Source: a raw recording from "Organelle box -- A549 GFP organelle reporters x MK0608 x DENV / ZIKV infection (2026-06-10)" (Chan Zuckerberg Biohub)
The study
Live A549 human lung adenocarcinoma cells, each well carrying one GFP organelle marker and one mCherry virus reporter, are filmed uninfected or infected with dengue or Zika virus, with MK-0608 (an inhibitor of viral genome replication) or its solvent DMSO.

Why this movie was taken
It is one of 16 fields of well D6 (Zika virus plus 30 µM MK-0608), in a collection comparing drug and infection arms; it was not chosen for what it shows. Top left: GFP-G3BP1, a stress granule marker (maximum projection, which may miss part of the cells' depth). Top right: label-free phase, one plane. Bottom left: mCherry pAL17, a ZIKV translocation sensor; from general knowledge, not the record, such sensors are anchored in the endoplasmic reticulum and enter the nucleus once cut by the viral protease. Bottom right: merge, GFP green, mCherry magenta. Spinning-disk confocal, 0.352 µm per pixel, gamma 0.7; the brightest parts can saturate. Only four frames, 0, 6, 12 and 18 h after the first; filming began a few hours after virus was added, dose not given. Cells can move, divide or detach unseen between frames. Bleaching, drift and focus are uncorrected.

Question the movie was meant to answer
In Zika-exposed cells given MK-0608, do the distributions of G3BP1 and of the virus sensor change over 18 h, and if so in which cells?

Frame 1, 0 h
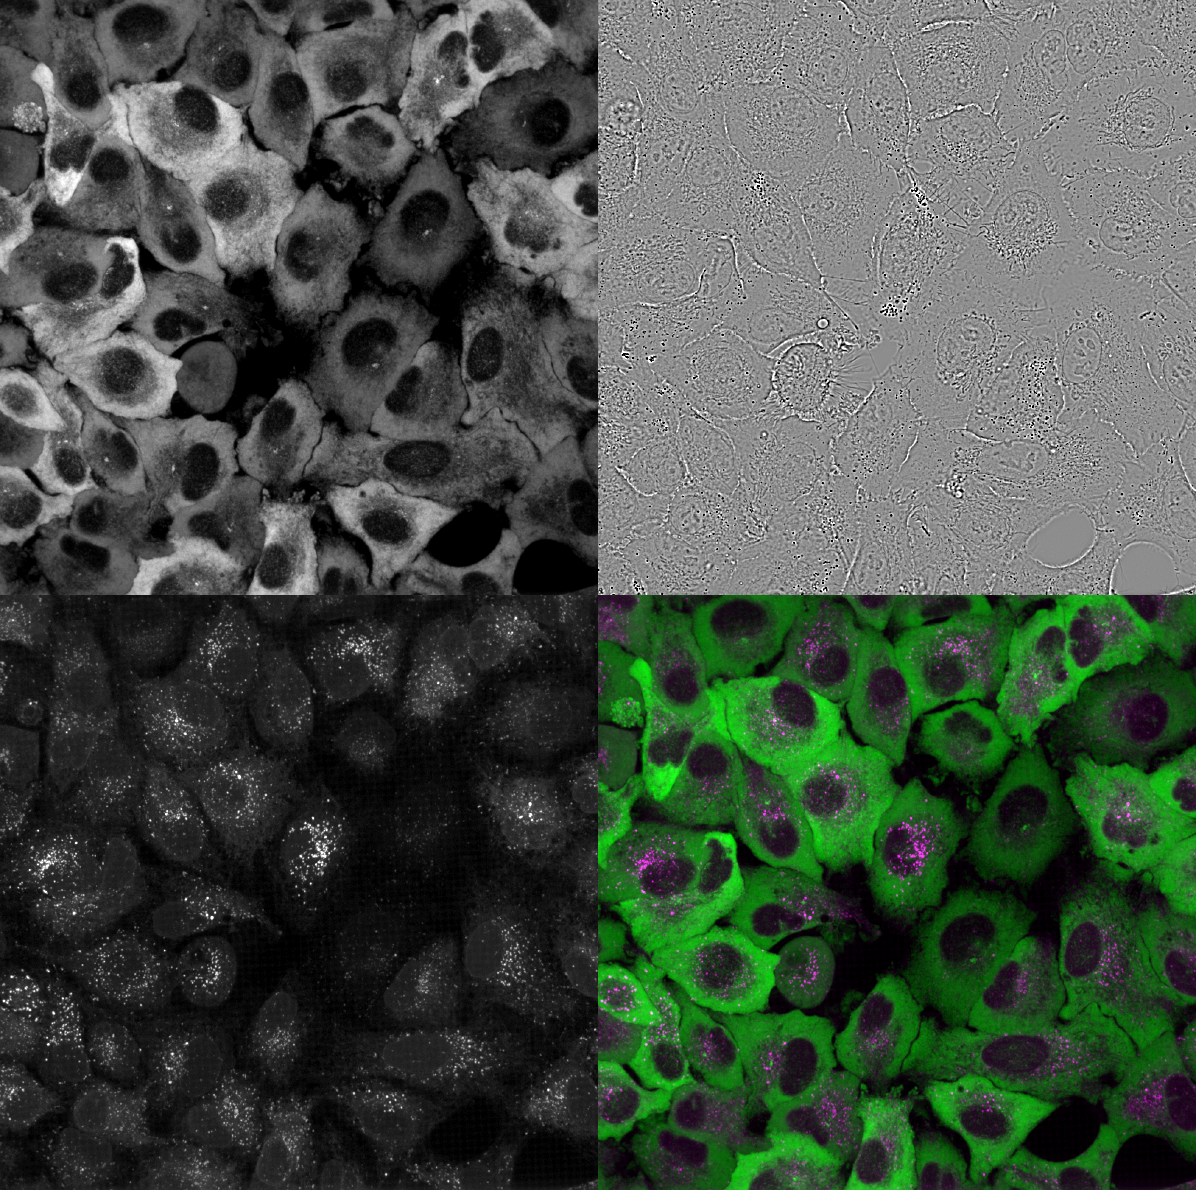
These A549 lung epithelial cells carry two reporters that ask different questions of an infection. G3BP1 is an RNA-binding protein normally spread through the cytosol; when translation initiation stalls, it condenses with untranslated mRNAs into stress granules. In other work, flaviviruses often suppress these granules, so their absence alone does not show that a cell is uninfected. The sensor reports viral protease, which is made when incoming Zika RNA is translated and becomes abundant once that RNA is copied. MK-0608 should block the copying, so nuclear sensor should stay low if the drug holds.

At this first time point the cells look largely unstressed. G3BP1 is smooth in the cytoplasm and low in nuclei, at levels that differ widely between neighbours. Several cells hold one or a few small bright foci, often near the nucleus, too sparse to be a clear stress granule response. The sensor sits mainly in perinuclear puncta, possibly mCherry accumulating in lysosomes, over a dim haze; some nuclei are faintly visible, but none is strongly filled. A few cells have almost no sensor and could report little. One rounded cell has G3BP1 throughout, with no dark nucleus, and retraction fibres in phase, so it is probably in mitosis.

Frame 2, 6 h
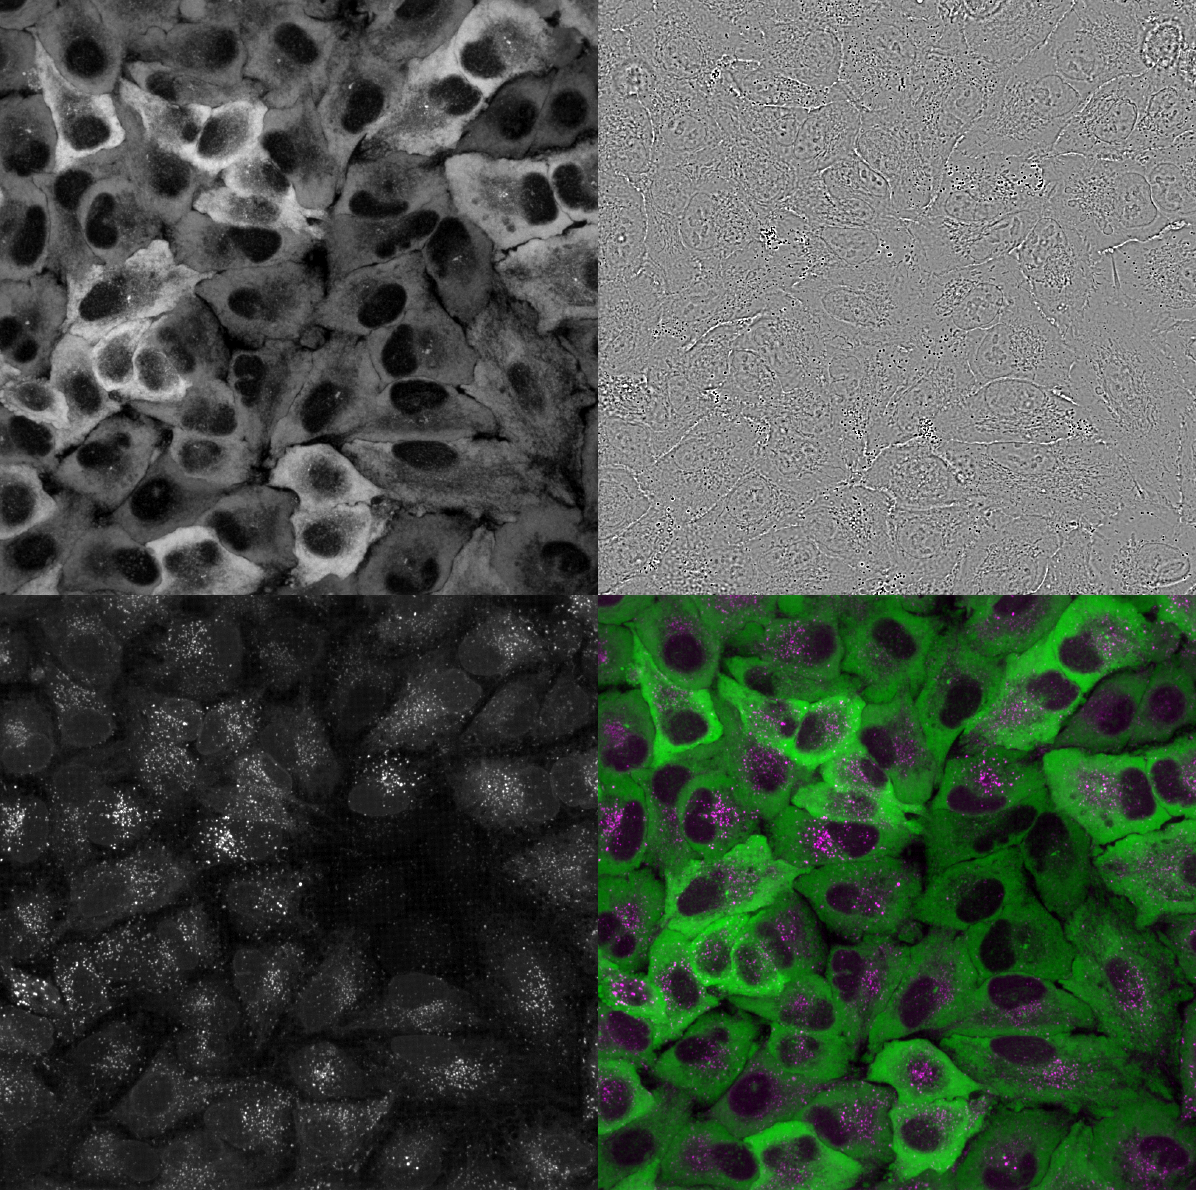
Over these six hours the A549 cells behave like a healthy, motile epithelial sheet, with no clear sign of a protease or stress response. They have spread and moved into the open spaces, so the gaps of 0 h are now mostly narrow seams. The rounded cell is gone from its place; some of the small G3BP1-dim cells now nearby could be its daughters. Its G3BP1-rich flat neighbour has apparently given way to a conspicuous pair of small cells just as rich in G3BP1, and near the upper right edge two G3BP1-dim cells lie where one was. Both cells have probably divided, unseen between frames.

G3BP1 remains diffuse in the cytoplasm and largely excluded from nuclei, with the same sparse foci. One bright cell has a cluster of fine foci beside its nucleus and a few round, G3BP1-free spots, probably vacuoles or lipid droplets; its neighbours do not share this pattern.

The sensor is still mostly perinuclear puncta. Several nuclei show as faint, even discs, much as before, and none is strongly filled. This fits MK-0608 limiting viral RNA copying, but uninfected cells or slow protease build-up would look the same. A patch of adjoining cells still has too little sensor to report.

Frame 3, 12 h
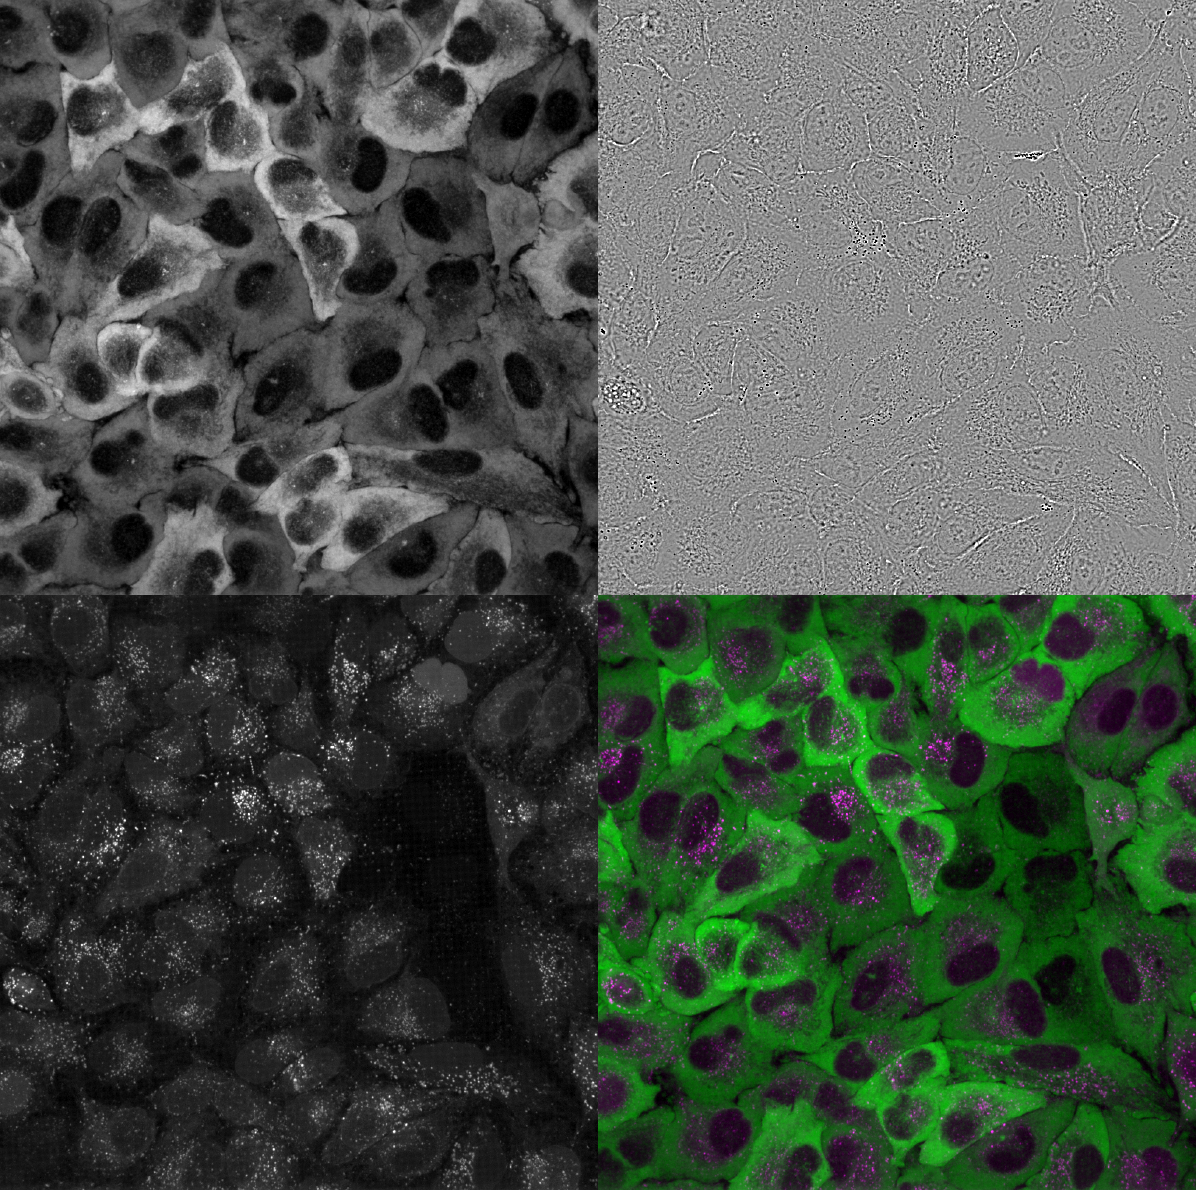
The A549 sheet keeps growing and rearranging without a visible stress response. G3BP1 stays diffuse in the cytoplasm, with only sparse juxtanuclear foci. Where two G3BP1-bright neighbours lay in the lower part of the sheet, there are now three, so one has probably divided unseen, although a cell could have moved in. One cell near the upper right edge has drawn into a narrow shape with phase-bright borders, perhaps retracting or preparing to round up.

Most sensor is still in perinuclear puncta and most nuclei remain faint. The clearest exception is a G3BP1-bright cell near the top, whose large, lobed nucleus now stands out more evenly and strongly than its neighbours'. This could be early release of cleaved sensor, from protease made off incoming RNA or from replication escaping MK-0608, but a thick nucleus or high sensor expression could look similar. Its G3BP1 remains smooth. The patch of sensor-poor cells persists as a coherent group, probably a clone with low expression rather than a virus effect.

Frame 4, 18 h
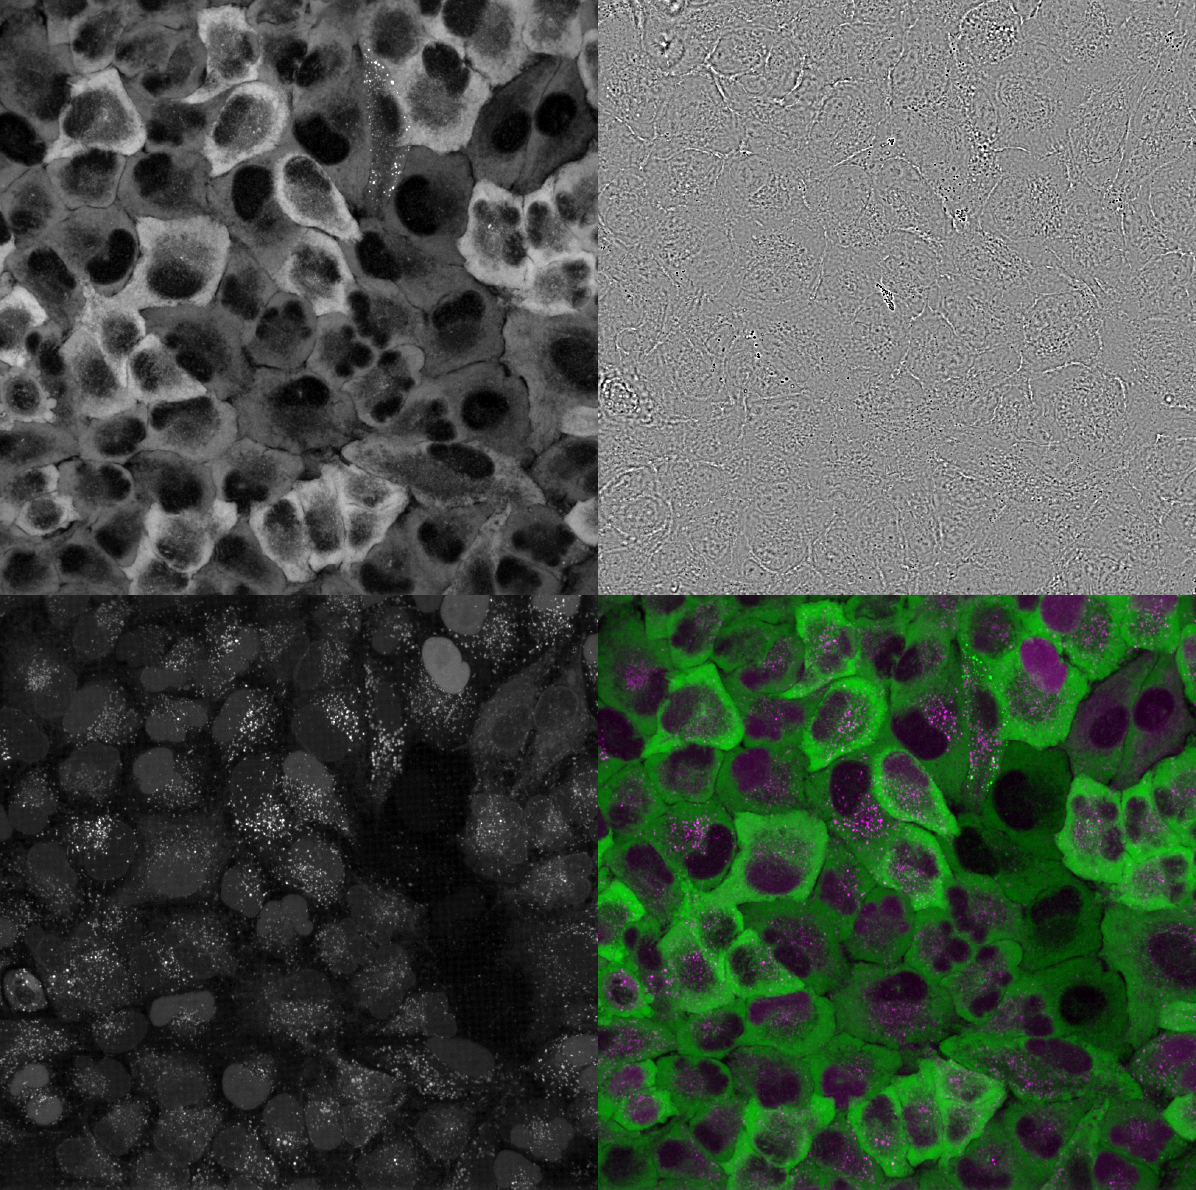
The clearest change is now nuclear sensor in a minority of cells. The G3BP1-bright cell near the top flagged at 12 h, apparently the same one, has a nucleus about 1.5 times brighter than then and nearly nine times its surrounding haze, which strengthens the case for protease-cut sensor entering it. Roughly seven other nuclei, scattered through the sheet, are moderately filled too. Uninfected fields at this time have few or none, with or without drug, whereas a Zika field without MK-0608 has most nuclei filled. Crowding alone is therefore an unlikely cause, and viral protease is the best explanation, from replication escaping the drug or from incoming RNA.

A different cell, narrow and next to that one, has dozens of bright G3BP1 foci against dim cytoplasm, probably stress granules. They overlap its sensor puncta no more than chance, and its nucleus is no brighter than its cytoplasm, so its sensor looks largely uncut. Such cells are common in the untreated Zika field and were not seen in the uninfected ones, so infection is a likely trigger, though unproven here. Elsewhere G3BP1 stays smooth.

A compact cell at the left edge is blebbing, probably dying; the movie does not show why. More nuclei look lobed or fragmented, but such nuclei also occur in uninfected fields, so virus is not needed to produce them. Sensor-poor cells remain uninformative.

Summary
G3BP1 stays spread through the cytosol unless stalled translation gathers it into stress granules. The Zika sensor should stay anchored in the ER until viral protease cuts it and lets mCherry enter the nucleus. MK-0608 should limit protease by blocking viral RNA copying, though not the translation of incoming RNA.

At 0 h, the A549 cells had smooth cytoplasmic G3BP1, sparse foci, and sensor mostly in perinuclear puncta. By 6 h, they had spread into most gaps, with little change in either reporter. At 12 h, one G3BP1-bright cell near the top showed raised nuclear sensor. By 18 h, apparently the same cell had a strongly filled nucleus, and roughly seven scattered cells were moderately filled. Most still kept puncta and faint nuclei. One neighbouring narrow cell held many G3BP1 foci, probably stress granules, and a compact cell at the left edge was blebbing. Meanwhile the sheet became crowded with smaller cells, consistent with continued division, although no division was seen directly.

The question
Yes, in a minority of cells. Sensor distribution changed in one G3BP1-bright cell near the top, from 12 to 18 h, and in several scattered cells at 18 h. G3BP1 clearly changed in one narrow cell at 18 h, whose nucleus held no more sensor than its cytoplasm. The strongly filled cell kept smooth G3BP1, so the two changes did not coincide here; in another field of this well, a cell with many foci did have a filled nucleus. The sensor-poor patch cannot report.

Other wells give this meaning. In one Zika field with DMSO, most nuclei filled from 12 h, the cytoplasmic sensor haze faded, and many cells gained G3BP1 foci. Three uninfected fields, two with drug, had few or no filled nuclei at 18 h and no foci-rich cells. This fits MK-0608 strongly limiting or delaying infection, with some protease activity remaining. The fields come from only one well per condition, so replicate wells are needed to measure efficacy, and shorter intervals to secure cell identities.

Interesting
First, many nuclei look lobed or divided into several bodies at 18 h, some in the sensor image too. Similar nuclei occur in uninfected wells with and without drug, so neither virus nor MK-0608 is required. Faulty mitosis or indentation by organelles are possible causes. I am fairly sure of the shapes, but not of the cause. Lamin and DNA labels with frequent imaging would test this.

Second, two adjoining G3BP1-dim cells near the upper right edge, where one such cell lay at 0 h, keep sensor that is hazy or network-like with few puncta, clearest at 12 and 18 h. This could be intact ER-anchored sensor, and the loss of haze in the untreated Zika field agrees. I am moderately sure; ER and lysosome co-labelling, with a protease-resistant sensor, would test it.

Third, the probable stress granules beside the brightest sensor nucleus could reflect a signal between neighbours, or an infection in that cell whose sensor is still uncut. Zika usually restrains stress granules, yet about a tenth of infected Huh7 cells showed them in other work (PMC6613768). With one example, the link to the neighbour is weak. Staining for eIF3 and viral RNA, with neighbour statistics across fields, would test both.

